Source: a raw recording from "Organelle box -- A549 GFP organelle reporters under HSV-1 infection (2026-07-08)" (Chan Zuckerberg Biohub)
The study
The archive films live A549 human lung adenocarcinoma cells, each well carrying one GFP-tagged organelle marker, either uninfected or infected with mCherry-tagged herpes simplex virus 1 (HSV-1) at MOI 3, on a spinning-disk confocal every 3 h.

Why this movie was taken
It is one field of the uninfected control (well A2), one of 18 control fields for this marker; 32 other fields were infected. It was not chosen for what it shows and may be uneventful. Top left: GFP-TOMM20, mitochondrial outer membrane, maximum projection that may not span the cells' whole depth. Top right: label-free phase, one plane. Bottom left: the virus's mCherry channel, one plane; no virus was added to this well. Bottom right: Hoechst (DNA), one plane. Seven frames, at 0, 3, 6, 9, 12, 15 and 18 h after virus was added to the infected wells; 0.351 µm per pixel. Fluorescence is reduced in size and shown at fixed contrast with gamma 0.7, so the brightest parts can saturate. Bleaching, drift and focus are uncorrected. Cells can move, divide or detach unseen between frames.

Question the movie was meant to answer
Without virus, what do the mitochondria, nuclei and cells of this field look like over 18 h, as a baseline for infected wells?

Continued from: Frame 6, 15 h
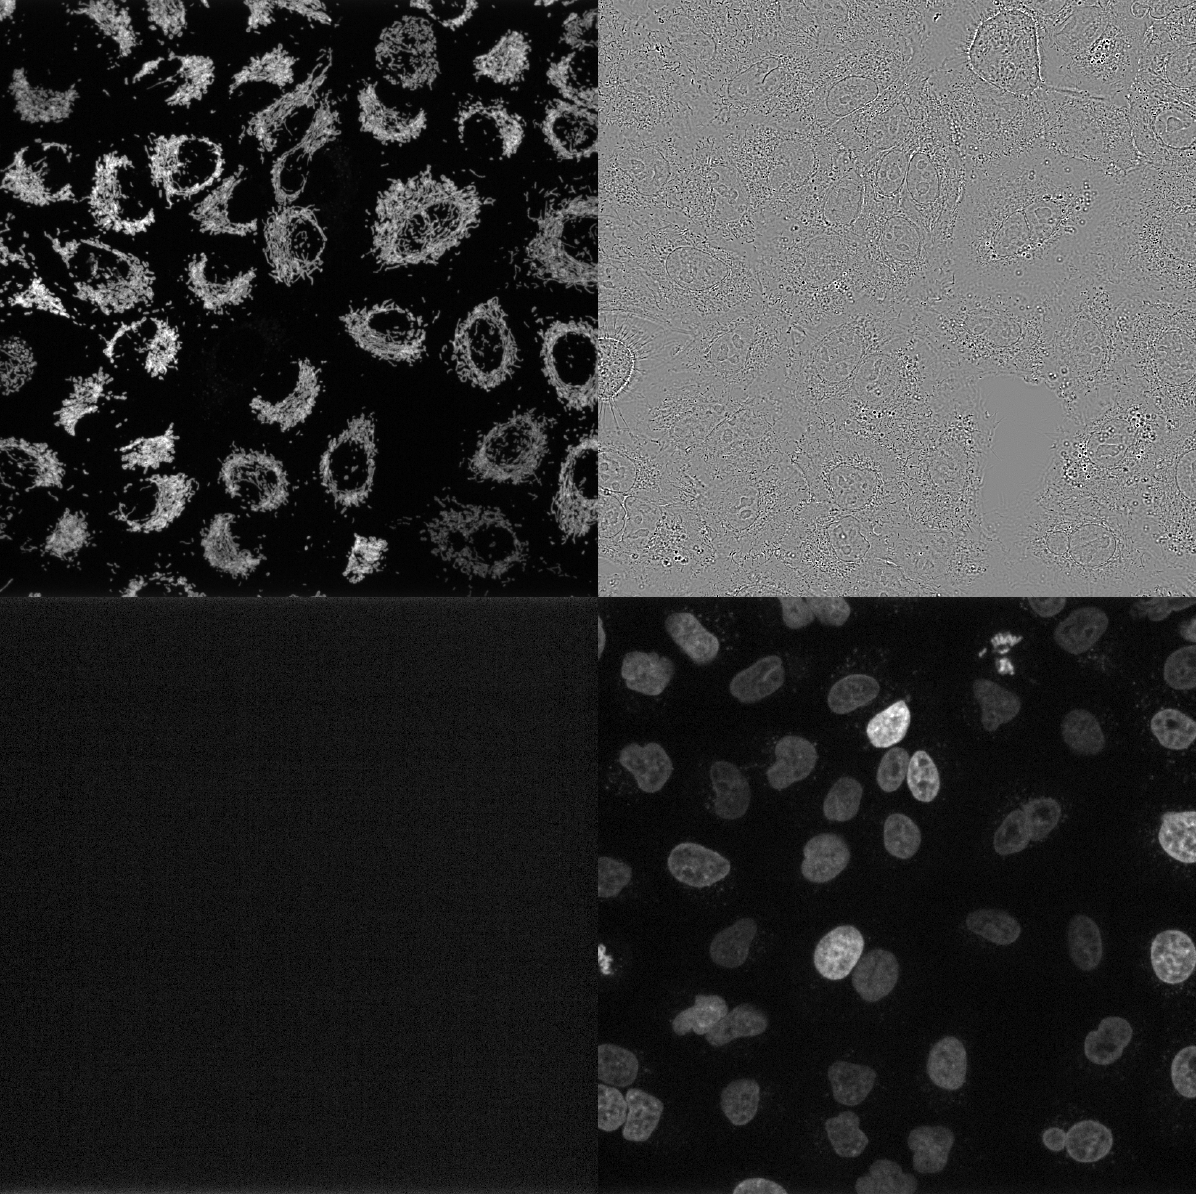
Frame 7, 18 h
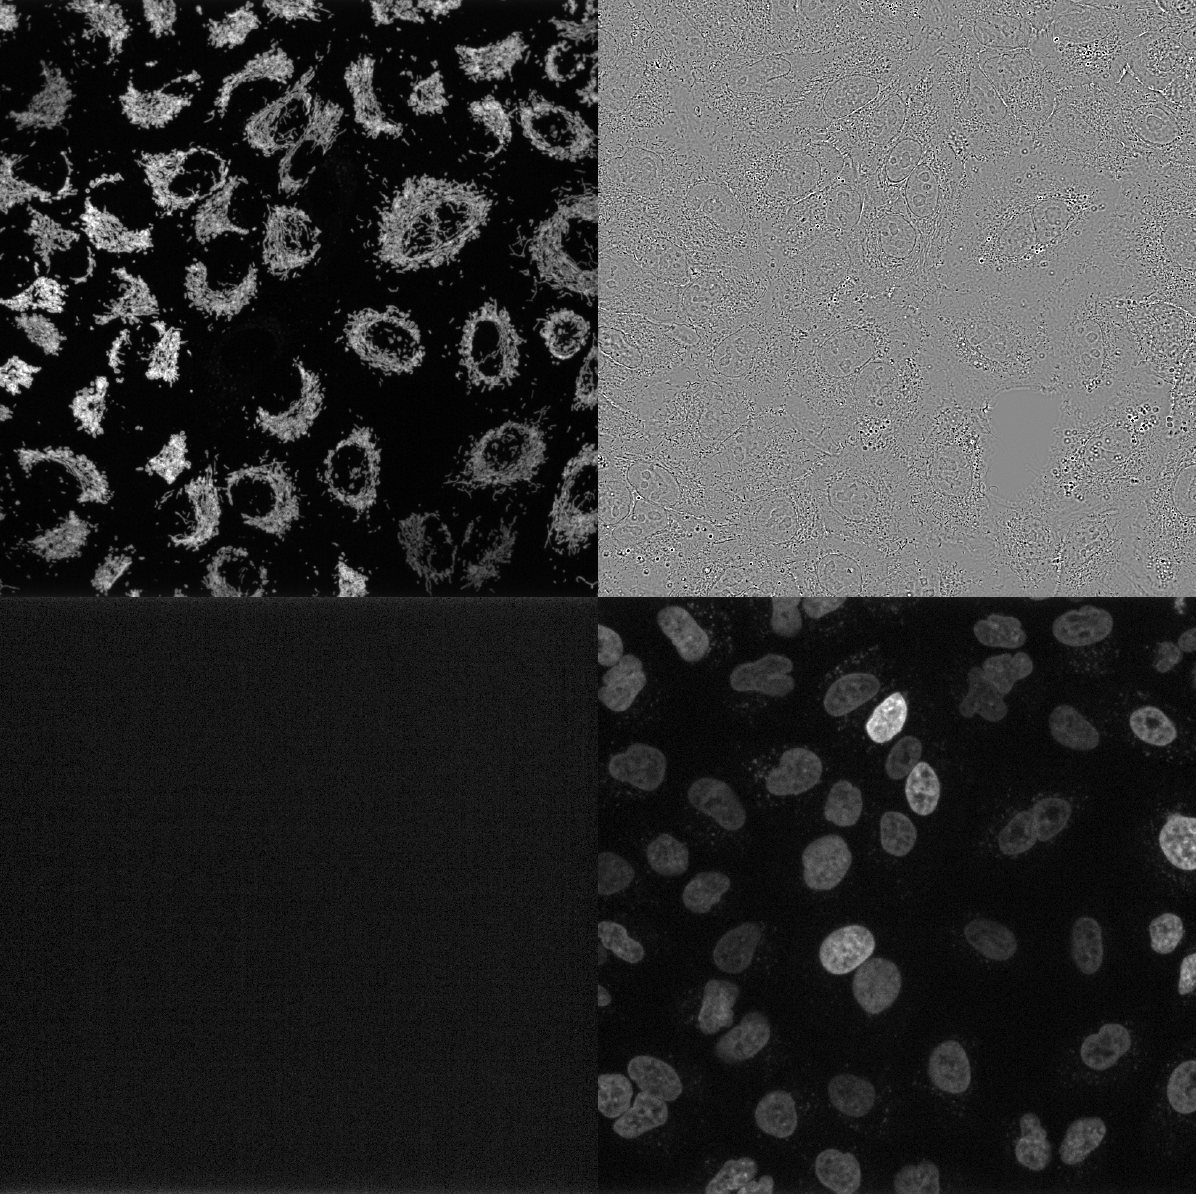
Several cells have finished mitosis, and the only condensed chromatin left is a small bright mass cut by the field's edge. The rounded cell with divided clumps and stray pieces has flattened into two: two dim nuclei now lie along the same axis with a new border between them, which favours a completed division. One daughter's nucleus is lobed and overlaps a neighbour's, itself deeply lobed. The other rounded cell, at the edge, has probably left two daughters too. A large nucleus inside a broad mitochondrial ring and another at the opposite edge have each been replaced by two smaller nuclei with separate GFP-TOMM20 sets.

The cell with the small Hoechst-positive body also seems to have divided: its faint network is now two, around two nuclei, and the separate body is gone, though one daughter nucleus carries a small lobe. If the body was a micronucleus, it did not stop the cycle and may have been reincorporated, as a minority are in HeLa cells (PMC7502055).

The paired nuclei still share one network, and both low-TOMM20 cells stay dim. Neighbours narrow the last large gap to about 600 µm², while mCherry stays at background. The uninfected baseline is thus proliferative, with varied mitochondrial shapes and occasional nuclear irregularities.

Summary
These A549 cells crawl, spread and divide until they nearly fill the field. At 0 h they formed patches, with about a quarter of the field bare. By 18 h visible nuclei had risen from roughly 37 to roughly 54, counting those cut by the field's edge, though migration also contributes. Only one large gap remained, and less than 2% of the field was bare.

Division was caught at 3 h (probable late anaphase or telophase), 6 h (probable metaphase) and 12 h (telophase), and two cells were rounded up at 15 h, one perhaps in anaphase with lagging pieces. Other divisions were inferred from one nucleus becoming two, at least three of them between 9 and 12 h.

In the division followed best, GFP-TOMM20 threads lay in both lobes at 12 h, then formed a separate cluster in each daughter by 15 h. The interphase network kept switching between perinuclear rings and one-sided crescents, probably through motor transport and changes in cell shape. The rounded cells' mitochondria were dispersed short pieces at 15 h, consistent with mitotic fission. A few cells stayed vacuolated, and I saw no clear cell death.

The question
This movie answers it clearly for its own field, as a qualitative baseline. Without virus, mitochondria are threads and short pieces gathered near the nucleus as rings or crescents, with no lasting field-wide collapse or fragmentation (0, 6, 9 and 18 h). Nuclei are mostly smooth ovals, but notches, lobes, a small satellite body and uneven Hoechst staining occur. The typical nucleus also lost about 40% of its Hoechst signal over 18 h, and about 30% in two other uninfected fields, perhaps through bleaching, dye loss or sharing dye among more nuclei. Cells proliferate and close gaps (compare 0 and 18 h), rounding briefly for mitosis (15 h). mCherry stays at background.

Crescents, lobed nuclei, fading Hoechst, vacuoles or rounding alone therefore cannot be attributed to infection. The answer is partial for rates and fine structure: 3 h sampling misses fission, fusion and many divisions, and TOMM20 does not report mitochondrial function.

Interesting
1. Two nuclei, apparently in separate mitochondrial sets at 0 h, shared what looks like one network by 3 h and kept it to 18 h without visible division. This could be cell fusion, sister cells rejoining after failed cytokinesis, or close overlap; a cell that was already binucleate is possible if I mistracked it. Confidence is moderate for the pairing, low for fusion. Test with a membrane dye, full z-stacks and mixed two-colour cells imaged every few minutes.

2. One cell carried a Hoechst-positive body about 8 µm across, half its nucleus's width, with about a fifth of their combined signal: a large micronucleus, or a lobe joined out of plane. Another cell's lobes regrouped into one folded nucleus by 15 h, so the lobe reading is real. The first cell apparently divided between 15 and 18 h and the body disappeared, perhaps into a daughter nucleus. Confidence is moderate for division, low for identity and fate. Follow H2B and lamin B1 live in z-stacks, with cGAS to report rupture.

3. Two cells kept bright Hoechst nuclei and almost no GFP-TOMM20 throughout. They may lack the reporter and export less Hoechst, or have a different DNA content. The pairing is clear in these two, but other equally bright nuclei sit in normal networks, so any link is speculative. Quantify many cells with endogenous TOMM20 staining, calibrated DNA content and an ABCG2 inhibitor.

